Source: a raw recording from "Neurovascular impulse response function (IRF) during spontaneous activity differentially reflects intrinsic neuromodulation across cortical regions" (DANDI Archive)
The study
The authors image the dorsal cortex of awake, head-fixed mice during spontaneous activity, tracking pupil, whisking and body movement as signs of arousal, to relate neuronal calcium, haemoglobin and released norepinephrine or acetylcholine.

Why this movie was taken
It is one resting-state recording of many, not chosen for what it shows; it may be uneventful. Female Thy1-jRGECO1a mouse, windows over both hemispheres, anterior up (possibly rotated or mirrored). Left: neuronal calcium (jRGECO1a). Middle: acetylcholine (GRAB-ACh). Right: total haemoglobin, i.e. blood volume. Brighter is more, relative to each pixel's clip median; black is outside exposed cortex. Ranges: calcium -6.0 to +19.2% dF/F, GRAB -3.5 to +9.5% dF/F, haemoglobin -2.7 to +5.6 uM. 181 frames, 0-54 s, 0.3 s apart; middle and right panels are sampled every 0.6 s with one interpolated frame between. No stimulus. Separate sensors logged the most body movement at 40-44 s and the widest pupil at 42-46 s, with an earlier pupil rise at 30-32 s. Single cells are not resolved; fluorescence is corrected for haemoglobin absorption, but vessel artefacts can remain; motion and bleaching are not corrected here. Spatial scale not recorded.

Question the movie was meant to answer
How do neuronal calcium, acetylcholine and blood volume vary over the cortex at rest, and does their relationship depend on arousal state?

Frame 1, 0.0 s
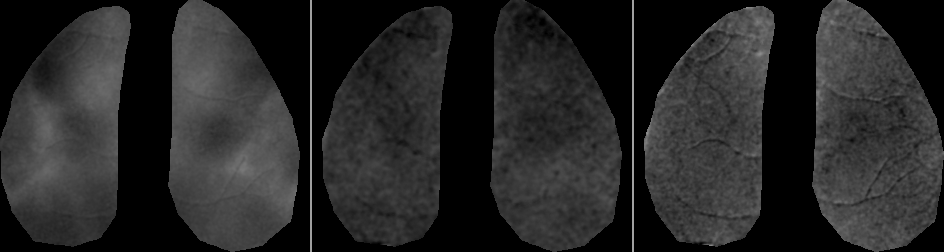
The dorsal cortex of an awake mouse is idling here, with no stimulus, so what varies is generated from within. Thy1-driven jRGECO1a reports calcium entry during spiking, mainly in excitatory pyramidal neurons; its widefield signal pools many cell bodies, dendrites and axons. GRAB-ACh reports extracellular acetylcholine, supplied to cortex largely by basal forebrain axons whose firing, in other work, rises with whisking, running and pupil dilation. Total haemoglobin reports blood volume: active neurons and glia signal arterioles to dilate, usually about a second or so later, while neuromodulators can also act on vessels. The recording asks whether these three signals keep the same relationship as arousal changes.

At this moment the neurons are modestly and unevenly active. Calcium is somewhat above its median over much of both hemispheres, with brighter lateral-to-posterior patches and quieter pockets, including one anterolateral in one hemisphere and one central in the other, so local networks are not firing as one. Acetylcholine sits near or below its median, lowest at the frontal poles, which fits a low cholinergic drive. Blood volume is close to its median and nearly uniform; the paired light and dark vessel edges probably reflect slight movement rather than dilation. A single frame cannot show whether these patches are rising or fading.

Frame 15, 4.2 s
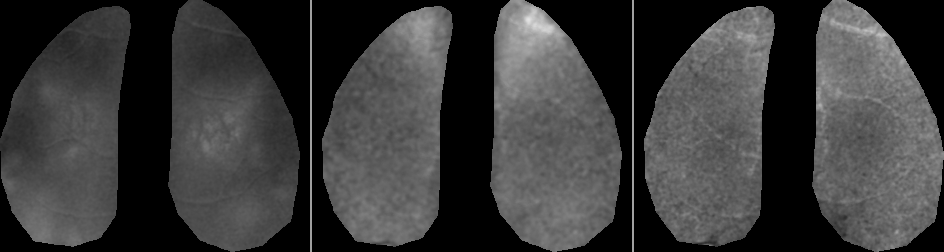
Acetylcholine rises abruptly across both hemispheres at the end of this interval, most strongly at the medial frontal poles, which had been the lowest regions until 3.0 s. Frontal tissue recovers to its median by 3.6 s and is far above it at 4.2 s. Because the gain spreads through tissue on both sides, it probably reflects synchronous release from basal forebrain axons, with denser or more strongly recruited input frontally. Movement could contribute at vessel edges, whose contrast flickers, but fits the broad rise less well. Whether it will last is not yet clear.

Neurons first fired in short, roughly mirrored episodes: anterolateral patches at 1.5 s, central and lateral patches at 1.8 s, both sets again by 2.1 s, with most activity gone by 3.6 s. At 3.9 s both central areas then fire together, crossed by fine dark vessels, while calcium rises over much of the cortex; this is weakening by 4.2 s. Callosal links or shared thalamic input could produce that symmetry. The acetylcholine peak thus accompanies a shared burst but lies in front of it, and its first step came before the burst, so local spiking alone does not set it. Blood volume is slightly raised frontally, but bright vessel edges make any dilation uncertain.

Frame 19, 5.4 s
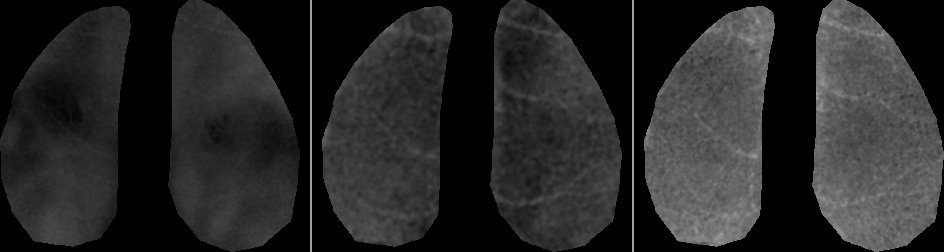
The acetylcholine rise proves brief: release evidently drops off, and the transmitter is cleared faster than it is replaced. GRAB-ACh falls over both hemispheres, losing its frontal peak by 4.8 s and ending below its median at 5.4 s, lowest in the medial frontal cortex of one hemisphere, where the rise had been strong. Acetylcholinesterase is the probable clearing enzyme, with the sensor's own unbinding also shaping the decay.

Neurons quieten too. The central calcium patches are gone by 4.5 s, and after a small lateral flare at 5.1 s in one hemisphere, deep troughs occupy an anterolateral-to-central area in one hemisphere and a central-to-lateral area in the other. Withdrawal of excitation or a shared synaptic down phase could explain this.

Blood volume crests at 4.8 s, about a second after the 3.9 s burst, and by 5.4 s has fallen back everywhere except posteriorly. The lag would suit a vascular response, but central tissue gains no more than its surroundings, so pulsation or movement could equally produce it. Haemoglobin and GRAB now fall together, so imperfect absorption correction could account for a little of the GRAB fall.

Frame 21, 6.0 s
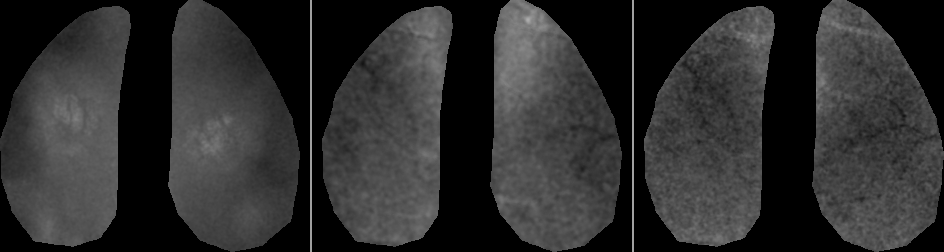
Neuronal activity rebounds from the trough as a rapid lateral-to-central sequence in both hemispheres. At 5.7 s calcium jumps along the lateral margins, with a smaller focus just medial in one hemisphere, while the central trough lingers there. By 6.0 s the flanks have quietened and mirrored central patches light up where neurons had been most silent, with fine vessels crossing them as dark lines. Callosal or thalamic drive probably recruits the two sides together, but 0.3 s sampling cannot separate a travelling wave from successive activation of separate areas, perhaps somatosensory.

Acetylcholine rises again by 6.0 s, strongest in medial frontal cortex, away from the calcium patches, which supports a frontally weighted cholinergic input.

Blood volume keeps falling from its 4.8 s crest and is below its median by 6.0 s over most of the cortex, least so frontally. A change this quick and widespread is unlikely to be arteriolar constriction alone; aliased heartbeat or movement could contribute. GRAB rises while haemoglobin falls, whereas a moment earlier the two fell together, so no fixed absorption error explains both changes.

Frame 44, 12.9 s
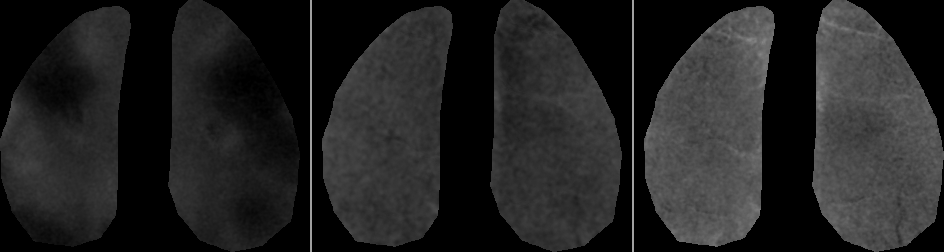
Cortical networks keep re-entering the same states, and acetylcholine rises most when the centres fire. At 6.9 s calcium falls steeply in a band from anterolateral cortex through both centres to the midline while the lateral margins stay active; at 7.2 s the lateral surge grows, more extensively in one hemisphere, and acetylcholine is low frontally. Mirrored central patches then light up at 9.6 s and again, more weakly, at 11.7 s, in much the same places as at 6.0 s. This recurrence suggests a fixed bilateral circuit, probably somatosensory, alternately excited and silenced. By 12.9 s neurons are broadly quiet, with the deepest troughs now anterolateral on both sides.

Acetylcholine makes a small medial frontal rise by 8.4 s, dips at 9.0 s, and peaks in medial frontal cortex at 9.6 s with the central burst. A slighter frontal rise by 12.0 s accompanies the weaker firing at 11.7 s. The two signals therefore share timing but not place, as a common input would produce.

Blood volume is widely raised at 10.2 s, 0.6 s after the shared peak, then partly falls by 10.8 s. The centres gain no more than the surrounding cortex, so this is not local coupling; heartbeat aliasing or movement remains possible because vessel edges reverse contrast.

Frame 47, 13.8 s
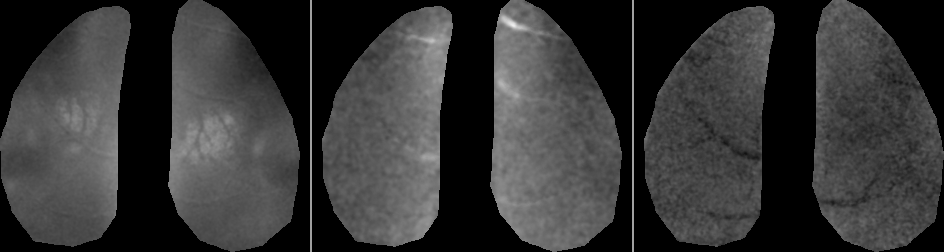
Cortical networks swing from silence to their broadest shared activation so far, with acetylcholine rising alongside. At 13.2 s the central trough deepens in both hemispheres while neurons along one lateral margin fire; by 13.5 s the silenced centres light up, with a larger anterolateral spread in one hemisphere. By 13.8 s calcium is raised over nearly all cortex, including medial and posterior areas, and fine vessels cross the mirrored central patches as dark lines. This supports a recurring flank-to-centre sequence, perhaps rebound from a synaptic down state, but the final spread suggests more global excitation.

Acetylcholine climbs between 13.2 and 13.8 s, most along the midline from front to back, so this release is less frontally confined than before. A brief basal forebrain burst probably contributes, though no arousal reading is given here.

Blood volume falls below its median, too soon to be a response to this firing. Because GRAB again opposes haemoglobin and is brightest along vessels, some of its rise may be imperfect correction or movement.

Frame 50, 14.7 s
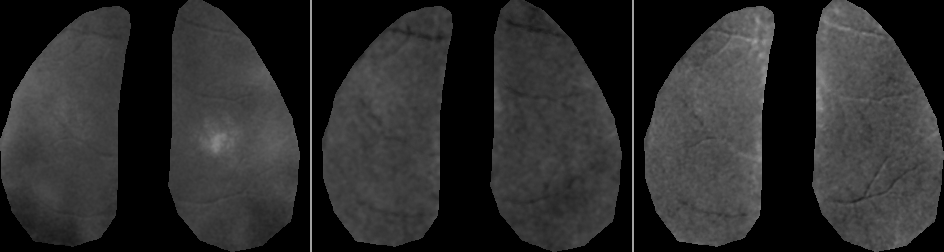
The shared activation ends almost at once: by 14.1 s calcium has dropped over most of both hemispheres and dimmed posteriorly, so much of the spiking probably stopped together, as in a cortical down state. What activity persists is local: an anterolateral-to-central band in one hemisphere and weaker central firing with a small lateral focus in the other. By 14.4 s similar bands run obliquely through both hemispheres, and the posterior trough remains in only one. At 14.7 s neurons fire again in a compact central focus, but strongly in one hemisphere only, so this usually mirrored area can be recruited almost without its partner; bilateral coupling is not obligatory.

Acetylcholine falls everywhere between 13.8 and 14.4 s and loses its midline excess, consistent with a brief release being cleared. Yet vessels flip from bright to dark in GRAB while frontal vessels brighten in haemoglobin, which weakens my reading of the 13.8 s midline rise as mainly release.

Blood volume rises by 14.4 s, most medially and frontally, away from the areas that had fired hardest. Local dilation would not be expected to take that shape, so pulsation or movement probably contributes.

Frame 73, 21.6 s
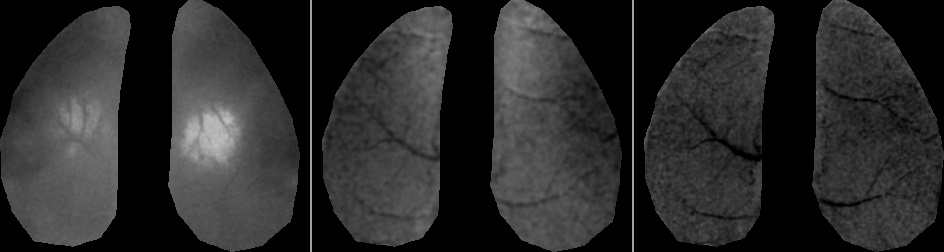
Cortical networks keep alternating between flank activity and central firing, ending in the strongest focal activation so far. Anterolateral neurons flare on both sides at 15.3 s while central and posterior cortex is suppressed; mirrored centres fire at 15.6 s, then hand over again to the anterolateral flanks at 16.2–16.8 s beside deep lateral troughs. Central bursts return at 18.0 and 19.5 s, with the centre itself a trough by 20.4 s. At 21.3 s posterior cortex falls briefly into a deep mirrored trough, and at 21.6 s both centres fire intensely, much more so in the hemisphere that fired nearly alone at 14.7 s. The sharp border suggests one discrete area, probably somatosensory; rebound excitation is a plausible cause.

Acetylcholine stays lowest frontally from 15.6 to 17.4 s, although the centres fired at 15.6 s, then rises at 18.0 s and is high in medial frontal cortex at 19.8 and 21.6 s. Its rises thus usually, but not always, accompany central firing, without sharing its location.

Blood volume is raised at 18.6–19.2 s, about a second after the 18.0 s firing, as dilation would predict, yet nothing comparable follows the 19.5 s burst. At 15.6 and 21.6 s it falls sharply with dark large vessels, too fast for a neurovascular response; movement or venous pressure could cause this.

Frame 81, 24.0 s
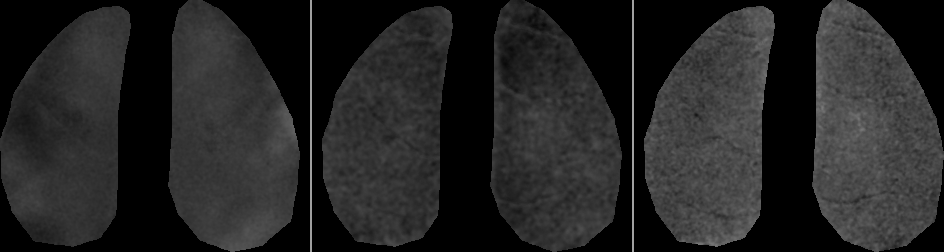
Central neurons fire two bursts, and blood volume now rises locally where firing was strongest, the clearest neurovascular coupling so far. The stronger burst outlasts its partner at 21.9 s. By 22.5 s both centres are silent while lateral neurons fire in the stronger hemisphere, then both centres fire again from 22.8 to 23.1 s, with the same asymmetry and footprint. Activity is low by 23.7–24.0 s. Repeated recruitment supports a discrete circuit cycling between excitation and suppression.

Fine vessels within the stronger focus fill with haemoglobin by 22.8 s, about 1.2 s after the first burst, and a faint local excess remains at 24.0 s, although overall blood volume barely changes after 22.2 s. Local arteriolar dilation probably explains this better than movement. The large vessel near the midline is dark at the same moment, so its change is separate from the arteriolar one.

Acetylcholine is high across cortex at 22.8 s, as high over the stronger firing centre as in medial frontal cortex, then falls, becoming lowest frontally by 24.0 s. This fits brief release and clearance; over the centre, residual haemoglobin error could add a little, and the bright frontal vessels could include movement.

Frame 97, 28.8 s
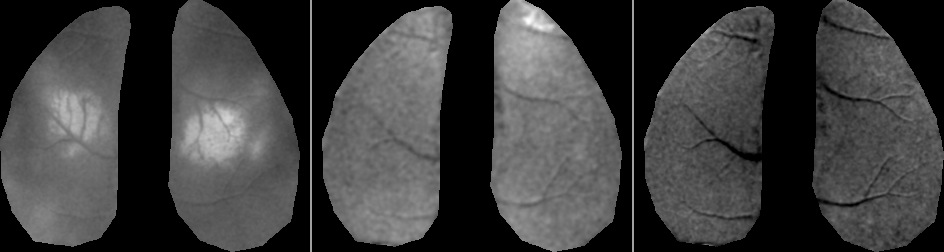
Cortex swings from quiet into its strongest shared activation so far, and acetylcholine reaches its highest level yet. Both centres fire at 24.6 s, then the dominant one carries the activity at 24.9 and 25.5 s and fires alone at 26.7 s, together with its own lateral margin. By 27.3 s calcium troughs span anterolateral and central areas, and one centre is still suppressed at 27.9 s. At 28.8 s both centres fire intensely with their usual sharp borders, while surrounding cortex rises too. Rebound from suppression may contribute, but the breadth suggests added common excitation.

Acetylcholine, lowest frontally at 27.0 s, is already rising there at 28.2 s, before the centres fire, and rises everywhere by 28.8 s, most at one frontal pole. A basal forebrain burst probably drives this, and it precedes the logged pupil rise at 30–32 s, fitting an emerging arousal. The intense polar spot beside a vessel may include movement.

Blood volume shows a faint excess over the dominant focus at 25.8–26.4 s, within about a second of its firing, supporting local coupling. At 28.8 s the tissue is near its median while large vessels are strongly dark. In other mice large draining veins lose haemoglobin at the onset of locomotion, before arteries fill (PMC11931294), so emerging movement may explain this.

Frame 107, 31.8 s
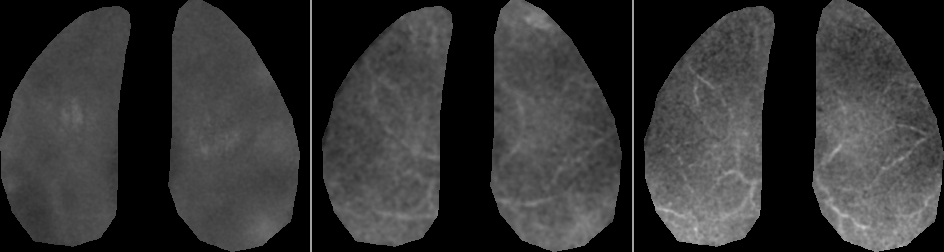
Cortex enters a more sustained active state, overlapping the logged pupil rise at 30–32 s, and surface arterioles dilate. Both centres keep firing from 28.8 to 30.6 s, longer than in earlier bursts, while posterior neurons join in at 29.4 s and stay active until about 31.5 s. Central firing dips at 30.9 s, returns strongly in the same two areas at 31.2 s and is nearly silent by 31.8 s, so this state still has gaps.

Acetylcholine stays high until 31.2 s, then falls, suggesting prolonged basal forebrain release. The branching lines in GRAB match haemoglobin-filled vessels and are probably imperfect correction.

Blood fills a branching vessel network by 30.0 s, about 1.2 s after the burst began, peaks at 30.0–30.6 s and partly remains at 31.8 s. Its delay, persistence and separation from neighbouring dark vessels, probably veins, support arteriolar dilation over movement. It extends well beyond the centres, and posterior vessels fill most and latest, where posterior firing had continued; local coupling there is the simplest cause, though upstream dilation or arousal-related signals may add to it. The veins darken again at 31.2 s, which could reflect movement or altered venous pressure.

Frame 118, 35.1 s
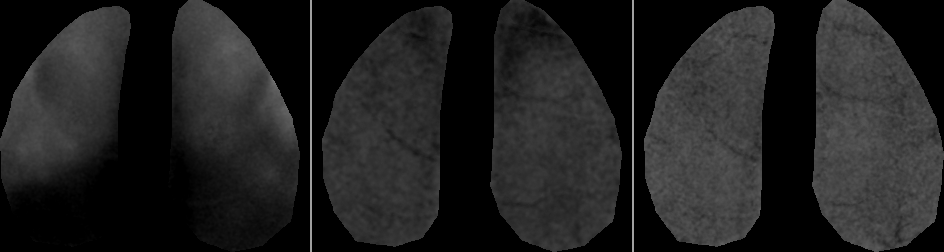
The active state breaks up, and posterior neurons fall repeatedly into deep, short silences. Lateral neurons stay relatively active at 32.4 s as frontal and posterior cortex quieten, both centres fire weakly at 33.0 s, then become troughs by 33.9 s while the flanks are active. Mirrored posterior troughs come at 32.7, 34.2 and, deepest, 35.1 s, when calcium drops below the display floor over posterior and medial cortex while the flanks stay bright. They share much the same footprint in both hemispheres, and one like it came at 21.3 s, which favours a synchronous down state, probably spanning visual and retrosplenial areas, over a chance fault in illumination. The other two signals are interpolated at 35.1 s and cannot test this directly.

Acetylcholine rises in medial frontal cortex at 33.0–33.6 s, mostly in one hemisphere, then falls lowest there by 34.8 s, fitting brief release and clearance.

Blood leaves the branching vessels by 32.4 s, but a diffuse posterior excess outlasts them and fades by 33.6 s, when blood volume is near its median and nearly uniform. Recovery over about two seconds after firing ended is plausible for arterioles and capillaries; the paired vessel edges at 32.4–33.0 s show that slight movement is present too.

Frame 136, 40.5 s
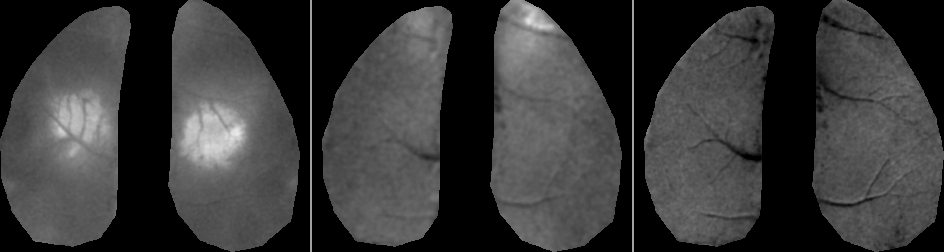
Cortex returns from quiet cycling to an intense bilateral burst as the logged movement period (40–44 s) begins. Posterior neurons recover from their silence over about a second, reaching the median by 36.0 s. One lateral margin fires at 36.0 s, the centres are weakly active at 36.9–37.2 s and more clearly at 38.7–39.0 s, and one centre is again suppressed at 39.6–39.9 s. At 40.5 s both fire strongly with their usual sharp borders. Limb movement or its sensory feedback may now drive these probable somatosensory areas, though their earlier bursts show that the circuit can also fire outside the period of greatest movement.

Acetylcholine, low frontally until 36.6 s, rises in medial frontal cortex at 37.2 s and again at 39.0 s, each time with weak central firing, and is climbing at one frontal pole by 40.2 s. Basal forebrain release probably accompanies emerging arousal, as at 28.8 s, but the vessel beside this pole makes movement a possible contributor.

Blood volume rises along one lateral margin at 36.6 s where neurons had fired 0.6 s earlier, supporting local coupling. Large vessels are strongly dark by 40.2 s, before central firing surges. Draining veins behave this way at locomotion onset in other mice (PMC11931294), so venous loss with starting movement is likely, and movement artefact remains possible.

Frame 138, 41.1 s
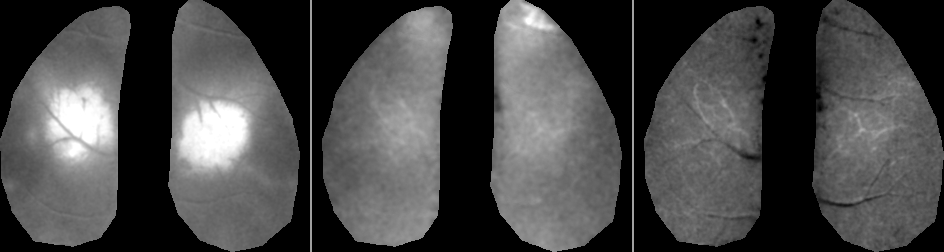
Neurons in both centres escalate rather than pausing, and the tissue above them begins to fill with blood. By 40.8 s calcium reaches the display ceiling in parts of both areas and stays there at 41.1 s, so its true peak is hidden. The borders remain sharp while surrounding cortex rises only modestly, as expected if strong sensorimotor drive during the logged movement adds to this discrete circuit, probably limb somatosensory cortex.

Fine branching vessels fill over the firing centres on both sides, including some that crossed them as dark lines in calcium at 40.5 s. They are not evident at 40.8 s, and 41.1 s is interpolated for this signal, so onset is uncertain but within about a second of the burst. The match in place favours local arteriolar dilation over movement.

Acetylcholine spreads from its frontal peak across central and posterior cortex, suggesting widespread basal forebrain release with arousal. It is already raised there at 40.8 s, while blood volume is still near its median, so vascular absorption error cannot explain the onset. The fine GRAB lines seen at 41.1 s match filling vessels and are probably residual absorption error.

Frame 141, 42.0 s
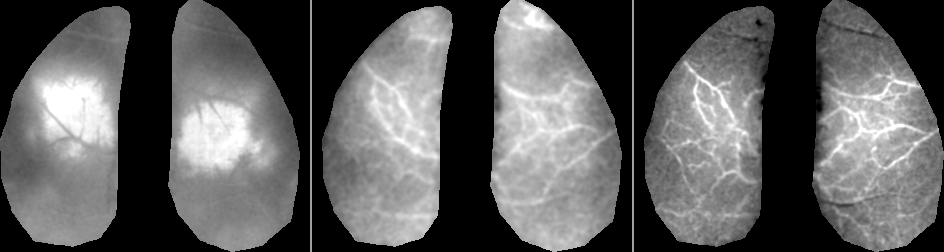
Arteriolar dilation now spreads from the firing centres into the larger surface vessels that probably feed them. At 41.4 s haemoglobin is raised mainly in short branches over both centres; by 42.0 s the filling has extended to thicker trunks reaching the lateral margins and to posterior branches. For the lateral trunks, which cross weakly active tissue, this centre-to-upstream order fits the retrograde dilation seen in awake mice, where it travels at about 1.6 mm/s (PMC7481125). Posterior filling follows a posterior rise in firing, so local coupling could produce it. A large posterior vessel stays dark and frontal blood volume stays low, so filling is selective; the dark one is probably a vein.

Neurons keep driving it: both centres remain near the display ceiling. At 41.7 s one expands anterolaterally and the other recruits an adjacent lateral patch, probably neighbouring body representations engaged by ongoing movement. Posterior calcium jumps at 41.4 s and stays high to 42.0 s, while frontal neurons stay comparatively quiet.

Acetylcholine appears broadly elevated, highest at one frontal pole and almost as high over the centres, consistent with the pupil widening logged from 42 s. The bright GRAB branches follow vessels, so that part, and some of the central excess, is probably residual absorption error rather than release.

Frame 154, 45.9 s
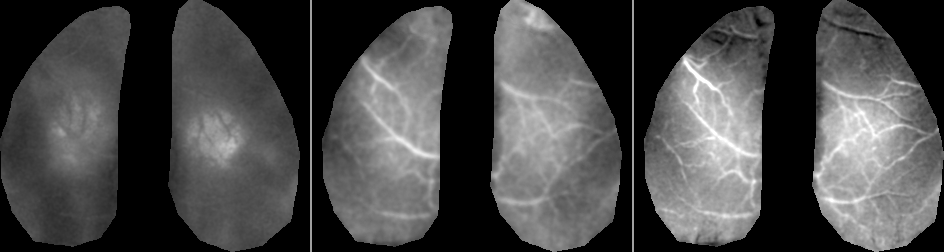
Firing is sustained for most of this interval and collapses only at its end, while blood volume remains raised. One centre intensifies at 42.9–43.5 s, including its posterior lobe, probably a neighbouring body representation. Posterior cortex surges at 42.6 and again at 45.0 s. Both centres weaken unevenly after 44.1 s but still fire strongly at 45.6 s; within the next 0.3 s calcium falls by more than half and the rest of cortex darkens with them. Logged body movement stays above its resting level until about 46 s, so losing movement-related input probably contributes; the abrupt final drop suggests a shared down state.

Blood volume spreads from branches into the tissue between them, densest over one centre, and stays on a plateau across central and posterior cortex while firing lasts. A thick trunk running to the midline, dark near the midline at 42.0 s, is strongly filled by 45.0 s, as expected if veins swell after arterioles. Frontal cortex stays low.

Acetylcholine peaks at 42.6 s, when paired vessel edges also betray movement, and remains high frontally until 45.0 s, before falling with the firing. The frontal signal has little haemoglobin change beneath it and is the safer measure of release; over the centres, vessel-shaped GRAB brightness suggests residual absorption error.

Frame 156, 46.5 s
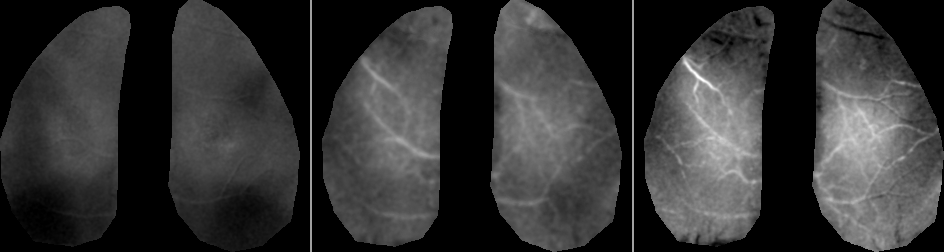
Central neurons finish falling silent between 45.9 and 46.2 s, and the silence is deepest in posterior cortex. Calcium drops from two sharply bordered centres to a small remnant in one of them. Such a fast loss, completed within about 0.6 s, suggests that excitation was withdrawn together, as in a shared down state; it coincides with the end of the logged body movement near 46 s.

Mirrored posterior troughs, probably including visual cortex, persist at 46.2 and 46.5 s. They have a graded border and no matching selective loss in the other two signals, so a neuronal down state is likely, as in the earlier posterior silences. Vessels now cross the silent tissue as faint bright lines, the reverse of their dark appearance during firing, perhaps because they dilute the neuronal change or are over-corrected.

Acetylcholine declines steeply across both hemispheres as the widest-pupil period ends, probably through reduced release plus clearance, though fading vessel-linked GRAB contributes.

Blood volume remains raised around the centres, outlasting firing as expected of slow vascular recovery, while it is already falling elsewhere and the midline trunk and its branches begin to empty.

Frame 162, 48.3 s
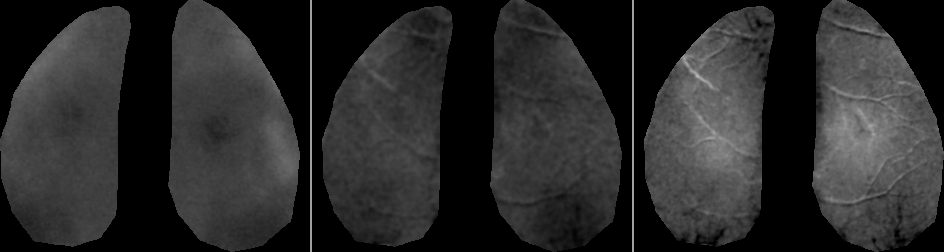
Central and posterior neurons pass through deep suppression, then recover at different rates. By 46.8 s both formerly active centres have become small calcium troughs, and these persist at 48.3 s while the flanks brighten, especially laterally in one hemisphere. The circuit has thus returned to its flank-to-centre alternation, perhaps with slow after-hyperpolarisation or inhibition following the long burst.

Posterior calcium reaches its minimum at 46.8 s and largely recovers by 47.7–48.0 s. Mirrored posterolateral troughs outlast several frames, favouring a down state, probably in visual cortex. The extra medial loss lasts only one frame, but it has the same shape as the brief posterior silences at 21.3, 34.2 and 35.1 s, so it probably belongs to the same recurring state; the other signals show no matching drop.

Acetylcholine continues falling to low levels, especially frontally, fitting reduced release as arousal wanes, although vessel-linked GRAB fades too.

The midline trunk and many branches lose blood, but a diffuse excess remains above the now-silent centres, showing vascular recovery outlasting firing. The sharper paired vessel edges at 48.3 s probably reflect slight movement rather than renewed dilation.

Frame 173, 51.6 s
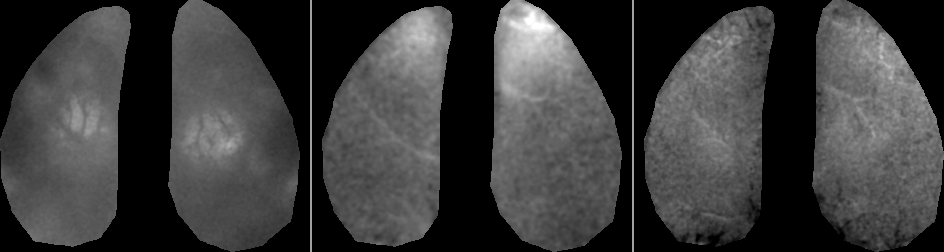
Cortical neurons leave their long post-movement suppression through the familiar flank-to-centre sequence, and acetylcholine is released again. The central troughs last until 51.3 s, most clearly in one hemisphere, while the anterolateral margins fire from 49.2 s and the lateral margins peak at 50.4 s. The flanks fall quiet at 51.0 s, the anterolateral margins flare once more at 51.3 s, and by 51.6 s both centres fire within their usual sharp borders, crossed by dark vessels. Recovery from inhibition or after-hyperpolarisation probably lets shared thalamic or callosal input recruit them.

Acetylcholine, lowest around 49.8 s, rises across cortex between 51.0 and 51.6 s, most in medial frontal cortex and more strongly in one hemisphere. Haemoglobin hardly changes over those 0.6 s, so imperfect correction explains this rise poorly; a basal forebrain burst is likelier, although the brightest polar spot may include movement. It comes after the logged widest-pupil period, so release is not confined to that arousal episode.

The diffuse blood excess above the centres has faded but not gone, and stays clearer in one hemisphere, so vascular recovery takes more than five seconds; any dilation from the new burst would come later.

